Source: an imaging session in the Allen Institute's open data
# In a mouse that ran for an hour, different layer 5 neurons take the lead as contrast rises

A grating at 5% contrast is a faint ripple on a grey screen. At 80% it is a set of bold stripes. In the upper part of layer 5 of this mouse's primary visual cortex, the two produced almost the same total activity, but the most active neurons were largely different. More than a quarter of the tuned cells responded best to the faintest gratings and lost most of that response as the stripes grew stronger. Only about a third preferred the strongest.

This was unexpected. A survey of the same mouse line, at a similar depth and with the same kind of grating, found layer 5 neurons to be "almost exclusively high contrast-preferring" (Millman et al., 2020, eLife). The animal here was also unusual: it ran for the entire hour, about 1.5 km. Its neurons had a second surprise in store. A strong grating could leave them more responsive to the next stimulus, where fatigue might have been expected.

## The cells and the experiment

Layer 5 pyramidal neurons are a main output of the cortex. They gather input on dendrites that reach up to the brain's surface, and send axons to other cortical areas, the striatum, the thalamus and the midbrain. The Rbp4-Cre line labels them without separating these projection types. Here they carried the calcium indicator GCaMP6f, in a four-month-old female.

A two-photon microscope sampled eight planes about 9.5 times a second. Four lay 294 to 370 µm deep, at the top of the labelled layer. They held 130 active neurons, counting a cell seen in several planes only once. The other four lay 20 to 35 µm deep in layer 1, and showed a mesh of labelled dendrites and axons.

The mouse had no task. It watched gratings drift in eight directions, each for two seconds, with one second of grey between them. Two 14-minute blocks mixed five contrasts from 5 to 80%, at a drift rate of one cycle per second (1 Hz). They alternated with two blocks that held contrast at 80% and varied the rate from 1 to 15 Hz. Six minutes of grey divided the session. The mouse exceeded 5 cm/s for 99.9% of the time, and its average speed rose from 31 cm/s in the first block to 51 cm/s in the last.

The basics were as expected. Fluorescence began to rise within about a tenth of a second of a strong grating's onset. Of the 130 neurons, 118 distinguished among the gratings, and the commonest preferred drift rate was 1 Hz. Below, activity is given either as the fractional change in fluorescence (ΔF/F) or as firing inferred from it. "Faint" means 5 or 10% contrast.

## 1. Different neurons lead in each range of contrast

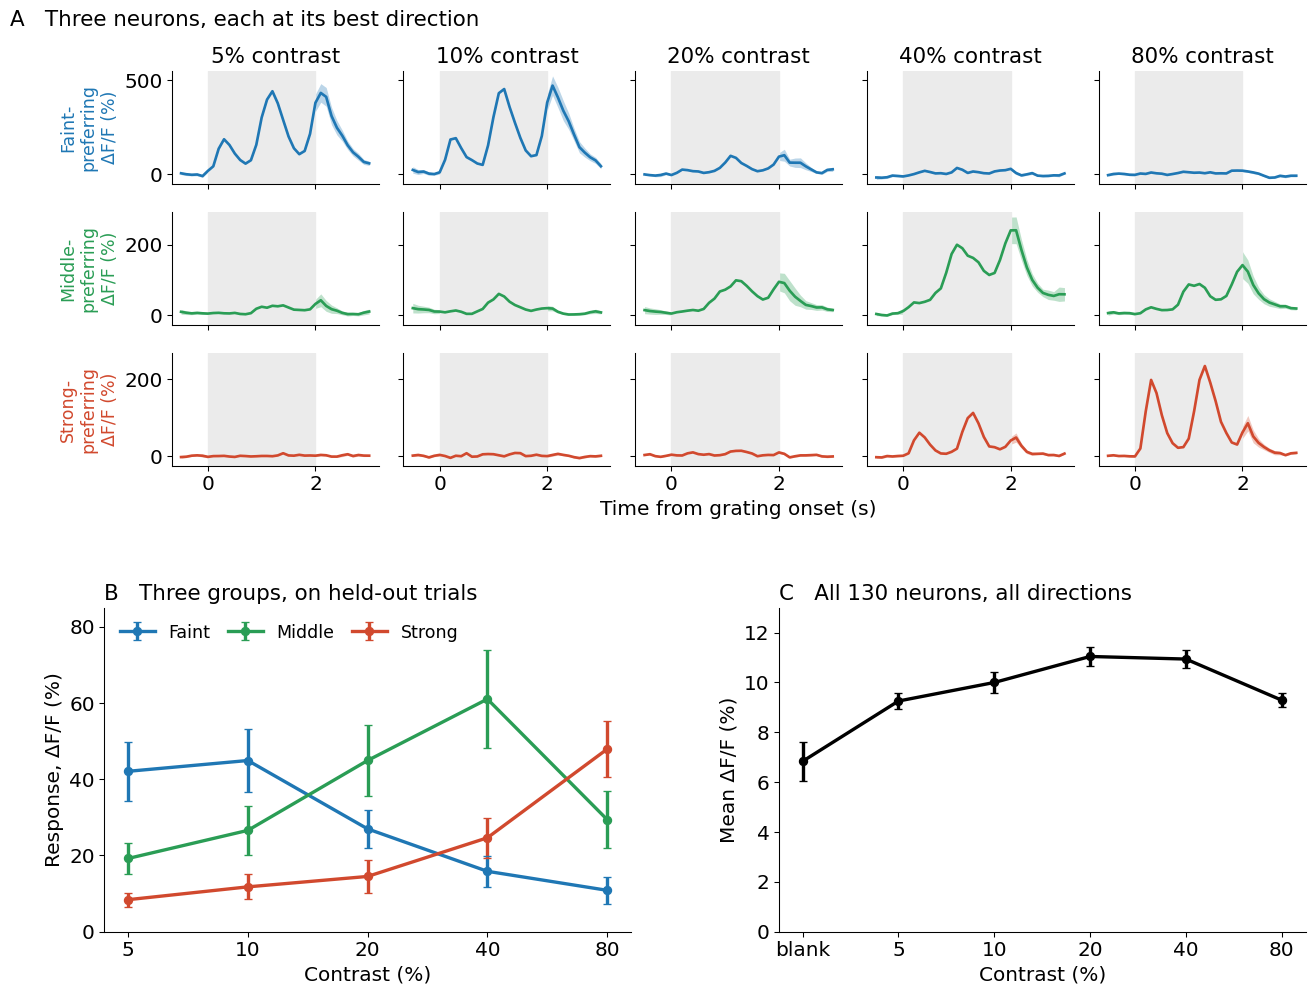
Of the 101 neurons tuned in the mixed-contrast blocks, 28 responded best to faint gratings, 37 to 20 or 40% contrast, and 36 to 80%. The three groups are convenient divisions of a continuous range. The top cell in panel A is an extreme case. It followed each cycle of a 5% grating and averaged 216% ΔF/F, yet gave only 7% to the same grating at 80%.

The preferences held on trials that played no part in sorting the cells (panel B). At their best direction, faint-preferring neurons gave 42% ΔF/F at the lowest contrast and 11% at the highest, which was their level on blank trials. Strong-preferring neurons did the reverse, rising from 8% to 48%. The middle group peaked at 61% and lost half of that when contrast doubled from 40 to 80%. Taken one at a time, 26 neurons responded significantly more to faint gratings than to the strongest, and 41 significantly less.

The handover was partial. Of the twenty cells that responded most at 5%, only about five were among the top twenty at 80%. Yet three quarters of the cells tuned for direction at 5% still carried some direction signal at 80%.

The gains and losses nearly cancelled (panel C). The population averaged 6.8% ΔF/F on the few blank trials, about 9.3% at both the lowest and the highest contrast, and 11% at 20 to 40%. Inferred firing told a similar story: a sixteenfold increase in contrast raised it by only about a tenth. Given minutes of grey screen, the population was about as active as it was during gratings, at 10% ΔF/F.

Glow from neighbouring fibres does not explain the preferences. The faint-preferring cells numbered 27 with no correction for that glow and 29 with all of it subtracted. Preferences were moderately stable between the two blocks, 34 minutes apart (rank correlation 0.50). The layer 1 mesh also responded most at 20% contrast, although it favoured 80% over 5%. Some light from the deep planes leaks into that signal, so it is only partial confirmation.

Other work suggests a mechanism. Millman and colleagues found that somatostatin interneurons, which inhibit pyramidal cells, respond at high contrast. VIP interneurons, which inhibit the somatostatin cells, respond at low contrast, especially during running. In that study the pyramidal cells that benefited were mainly in the upper layers. A reasonable guess is that the same switch reached layer 5 here. Faint patterns would meet little inhibition, while strong patterns would recruit enough to shut the most sensitive cells down.

Direction offers a weak clue in favour. VIP cells prefer front-to-back motion, and the layer 5 population fired 54% more for faint gratings moving broadly front to back than for the reverse. But it had a 25% bias at the highest contrast too, and the two biases did not differ reliably.

## 2. The population reports the direction of a 5% grating

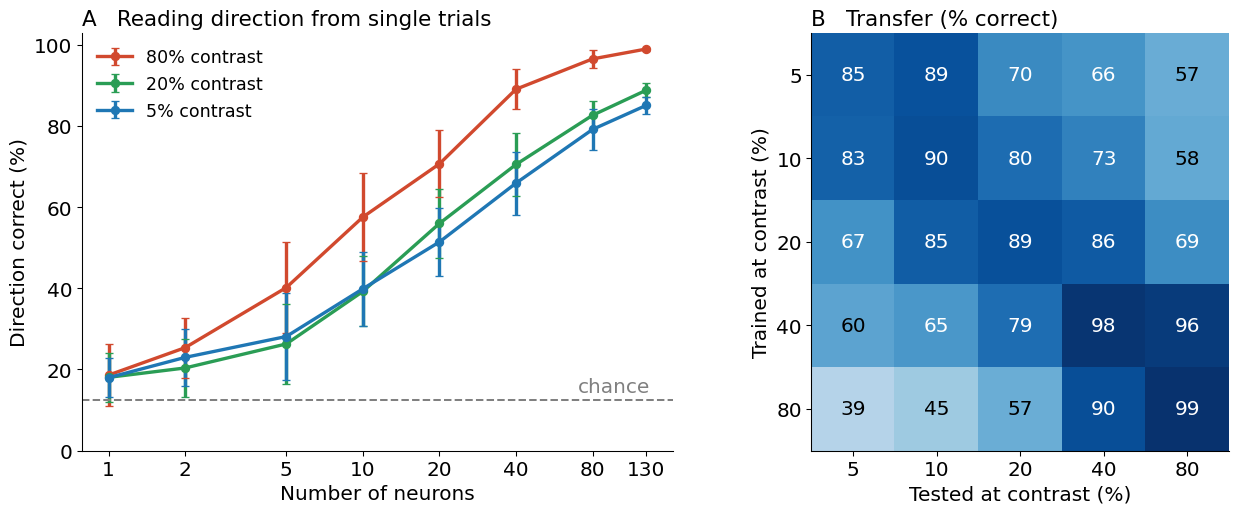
On single trials, the 130 neurons identified which of eight directions a 5% grating was moving 85% of the time, against a chance level of 12.5%. At 80% contrast they were right 99% of the time. Twenty randomly chosen cells gave 51% for the faintest gratings and 71% for the strongest, and forty gave 66% and 89% (panel A). Roughly, the faintest stimulus took two to three times as many neurons for the same accuracy. The mouse's running carried no information about the direction of the faintest gratings, and only a little about the strongest (24% correct).

Because the most active cells change with contrast, a readout fitted to strong gratings does poorly on faint ones. Trained at 80% and tested at 5%, it was right only 39% of the time (panel B). That is still three times chance, so the two codes overlap. Nor do the faint-preferring cells have a monopoly: without them, accuracy at 5% fell only to 77%. A single readout trained on all contrasts reached 94% overall. A target circuit could therefore, in principle, recover direction across this whole range with one fixed set of connections.

The same handover makes contrast itself readable. The pattern across cells identified which of five contrasts was shown on 76% of trials. The size of their summed response managed 25%, close to the chance level of 20%, and its time course about 45%. Two thirds of the pattern's errors were confusions between 5 and 10%. In this population, contrast is carried mainly by which cells fire, and partly by when.

## 3. Strong gratings evoke a burst, a lull and a slow recovery

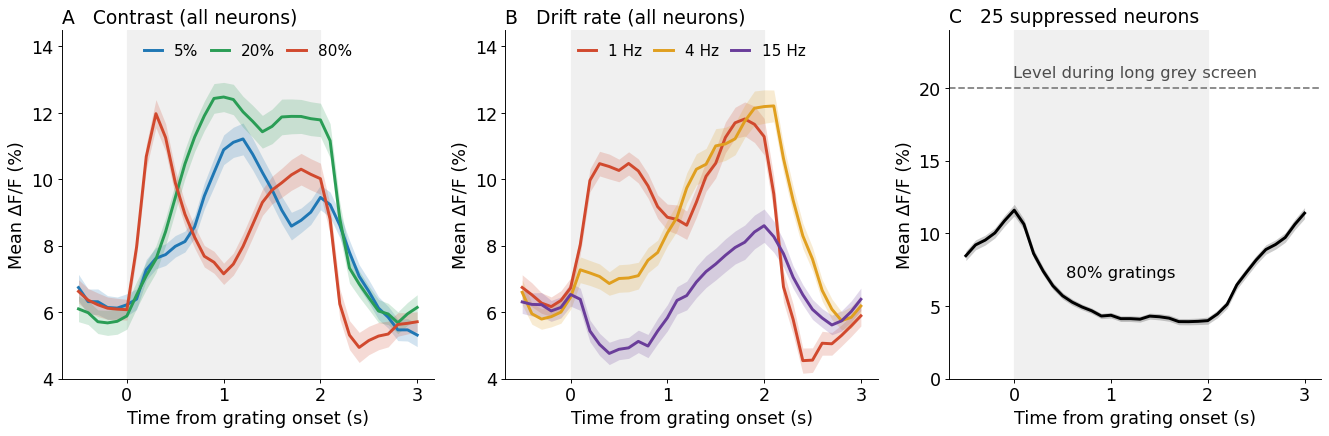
Equal totals hid very different time courses (panel A). At 80% contrast the population peaked 0.3 seconds after onset, fell most of the way back by one second, and then climbed again. At 40% the first peak came at 0.6 seconds, at 20% at 1.0 second, and at 5% at 1.2 seconds. One second into the stimulus, these neurons were more active for the faintest grating than for the strongest. The lull was shallower in the blocks where every grating was strong (panel B, 1 Hz).

Part of this shape could come from cells following the individual stripes, since these gratings repeat once a second. Faster gratings remove that ambiguity, and they also produced a slow climb (panel B). At 8 and 15 Hz, average inferred firing did not rise at all in the first half second, but had doubled by about a second and a half. At 15 Hz the population first dipped below its starting level, from 6.2 to 4.9% ΔF/F. The climb appeared in both blocks, while running speed changed by less than 1 cm/s on average.

A plausible explanation is that a strong stimulus recruits inhibition quickly, and that this inhibition then weakens over a second or two. In layer 2/3, many pyramidal cells are known to gain strength during a sustained grating, a process called sensitization that depends on somatostatin interneurons (Heintz et al., 2022, Nature Communications). Inhibition was not measured here, and a build-up of calcium or of recurrent excitation could add to the climb. So could movements of the eye or pupil, for which there were no measurements.

## 4. One neuron in five is held down by strong gratings

Twenty-five neurons, 19% of the population, fired significantly less during 80% gratings than in the grey gap just before. The typical one fell to 37% of its rate in the gap. Their activity dropped soon after onset, stayed low, and began to recover when the grating vanished (panel C above).

This was more than the decay of a response to the previous grating's disappearance. In 22 of the 25, firing during gratings was also below the level seen in six minutes of uninterrupted grey. The drop was visible in the uncorrected fluorescence of 24. As a group they did not overshoot the long-grey level in the gap. They did, however, fire about 60% more in the gap after a strong grating than after a faint one, which suggests a rebound.

Suppression and a liking for faint stimuli were linked, in part necessarily, since both imply little activity at 80%. Eleven of the 28 faint-preferring cells were suppressed, against only 2 of the 36 strong-preferring cells. On the long grey screen, the typical faint-preferring cell was about 3.5 times as active as the typical strong-preferring one. These may be neurons that sit close to threshold, so that a little input drives them and strong inhibition has something to remove. A test with only strong gratings would label several of them "suppressed by contrast" and miss their best stimulus altogether.

## 5. A strong grating boosts the response to a faint one

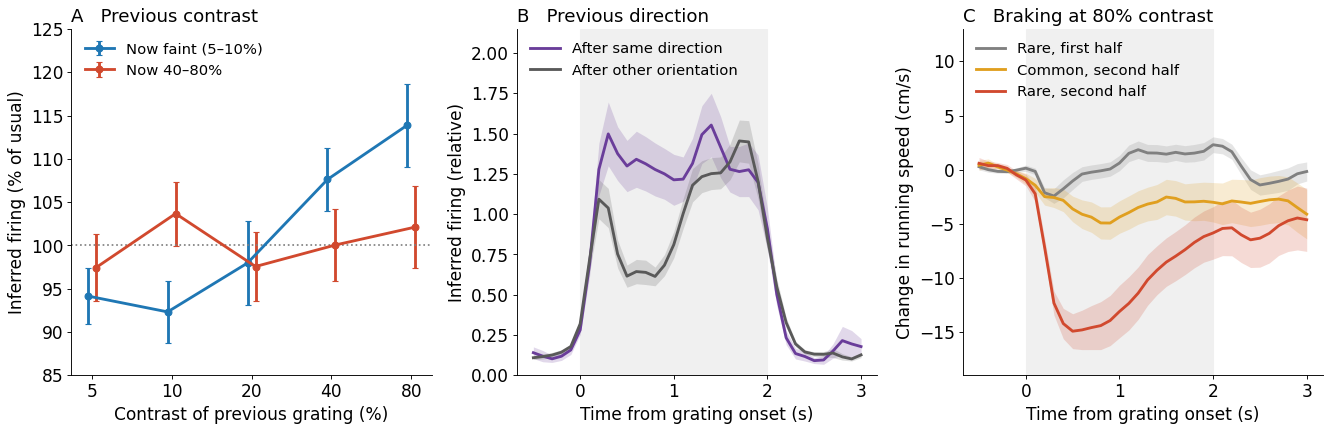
Ordinary adaptation predicts that a faint pattern should evoke less activity just after a bold one. These neurons did the opposite. Their response to a faint grating was 22% larger after an 80% grating than after another faint one (95% confidence interval 11 to 34%). The boost grew with the previous contrast (panel A), and appeared in both blocks, at 23% and 21%. Among faint-preferring cells it reached 34%.

The effect was selective and brief. Responses to 40 and 80% gratings changed by only 1%, and the grating shown two trials earlier left no detectable trace. The boost was clear for gratings at 10% contrast, but smaller and not significant for those at 5% alone.

One rival reading is that faint-preferring cells simply tire when they fire twice in a row. That may contribute, but a boost of 17% remained in cells that the previous grating does not drive. This also argues against leftover calcium. Allowing for running speed and time in the session did not remove the effect.

The probable cause is an after-effect in the network, because firing was already 28% higher in the grey gap, mostly among the suppressed cells. Inhibition that has just worked hard may be weaker for a few seconds, or cells may rebound on release from it. Heintz and colleagues found that sensitizing cells in layer 2/3 are the main ones to signal a drop in contrast. Layer 5 could inherit this property or produce it locally.

## 6. Repeating a direction strengthens the early response

A second kind of memory appeared in the blocks where every grating was strong. On 65 trials a grating happened to move in the same direction as the one before. Cells that favoured that grating fired 59% more in its first second than they did after a different orientation (95% confidence interval 42 to 79%). Late in the stimulus the difference was only 4%. Averaged over drift rates, the usual lull was largely filled in (panel B above).

The gain depended on drift rate. At 8 and 15 Hz, where responses normally build slowly, early firing doubled, as though the circuit had resumed where it left off. At 1 and 2 Hz it rose by about 35%, and a burst was still followed by a dip.

The change was widespread, with increases in 60 of the 85 cells that could be compared. It was as large in cells that had been quiet during the first grating, so a cell's own recent firing was not required. A previous grating moving the opposite way, which has the same stripe orientation, gave a smaller gain of 25%.

Two results limit the finding. It did not appear in the mixed-contrast blocks, even on the 15 repeats that followed a 40 or 80% grating. And most repeats in the all-strong blocks involved a change of drift rate. The 15 exact repeats there showed a smaller early gain and a hint of a reduced late response, so ordinary adaptation may operate alongside it.

One guess would tie this to the slow climb in finding 3. Suppose the inhibition behind the lull is partly specific to direction, wears down during a strong grating, and needs more than a second to recover. A repeat would then arrive to find that inhibition still weak. Eye movements carried over from the previous grating are an untested alternative.

## 7. In one block the mouse brakes for strong gratings, but braking does not explain the tuning

In the second mixed-contrast block, the mouse usually slowed sharply when an 80% grating appeared (panel C above). It lost an average of 13 cm/s from a starting speed of 48, and slowed by more than 5 cm/s on 38 of 47 trials. Lower contrasts caused no slowing. The identical grating cost only 4 cm/s in the following block, where all gratings were strong. This could be a startle that fades when the stimulus becomes common. But rarity alone was not enough: in the first block, when strong gratings were about as rare and the mouse ran more slowly, it lost under 1 cm/s.

Braking could have accounted for the loss of activity at high contrast, but it did not. The population's contrast curve had the same shape in both blocks. Faint-preferring cells gave 9% ΔF/F to the strongest grating at their best direction whether or not the mouse braked, and the lull occurred either way. The opening burst was 28% larger when strong gratings were rare, but the difference was clear only in the second half, so rarity cannot be separated from braking. Within a block, the burst's size did not significantly predict how hard the mouse slowed, so there is no evidence that these neurons triggered the brake.

Speed itself mattered little to the population's total firing (correlation about −0.1 in the second half, when speed varied most). The pattern across all 130 cells did predict speed, with a correlation of 0.65. But the cells' resting brightness predicted it equally well, which points to small movements of the brain. Using only large calcium transients, the population reached about 0.3.

## What remains open

This one session shows that upper layer 5 can carry a precise signal about very faint motion, divide the contrast range among its cells, and respond more to some stimuli after a strong one. It does not show why this mouse differs from the published survey.

Sustained running is one candidate. Acetylcholine input to visual cortex signals locomotion, and stimulating that input makes layer 5 responses larger and faster (Yogesh and Keller, 2024, eLife). But the survey's mice also ran part of the time. This mouse never rested, so there is no still condition to compare, and its contrast curve was much the same at 31 and at 46 cm/s. The particular cell types sampled at the top of layer 5 could matter as well, as could the calibration of the screen and the survey's different way of classifying cells. The running explanation makes a clear prediction: in a mouse that sometimes stops, the faint-preferring neurons should lose their responses when it does.

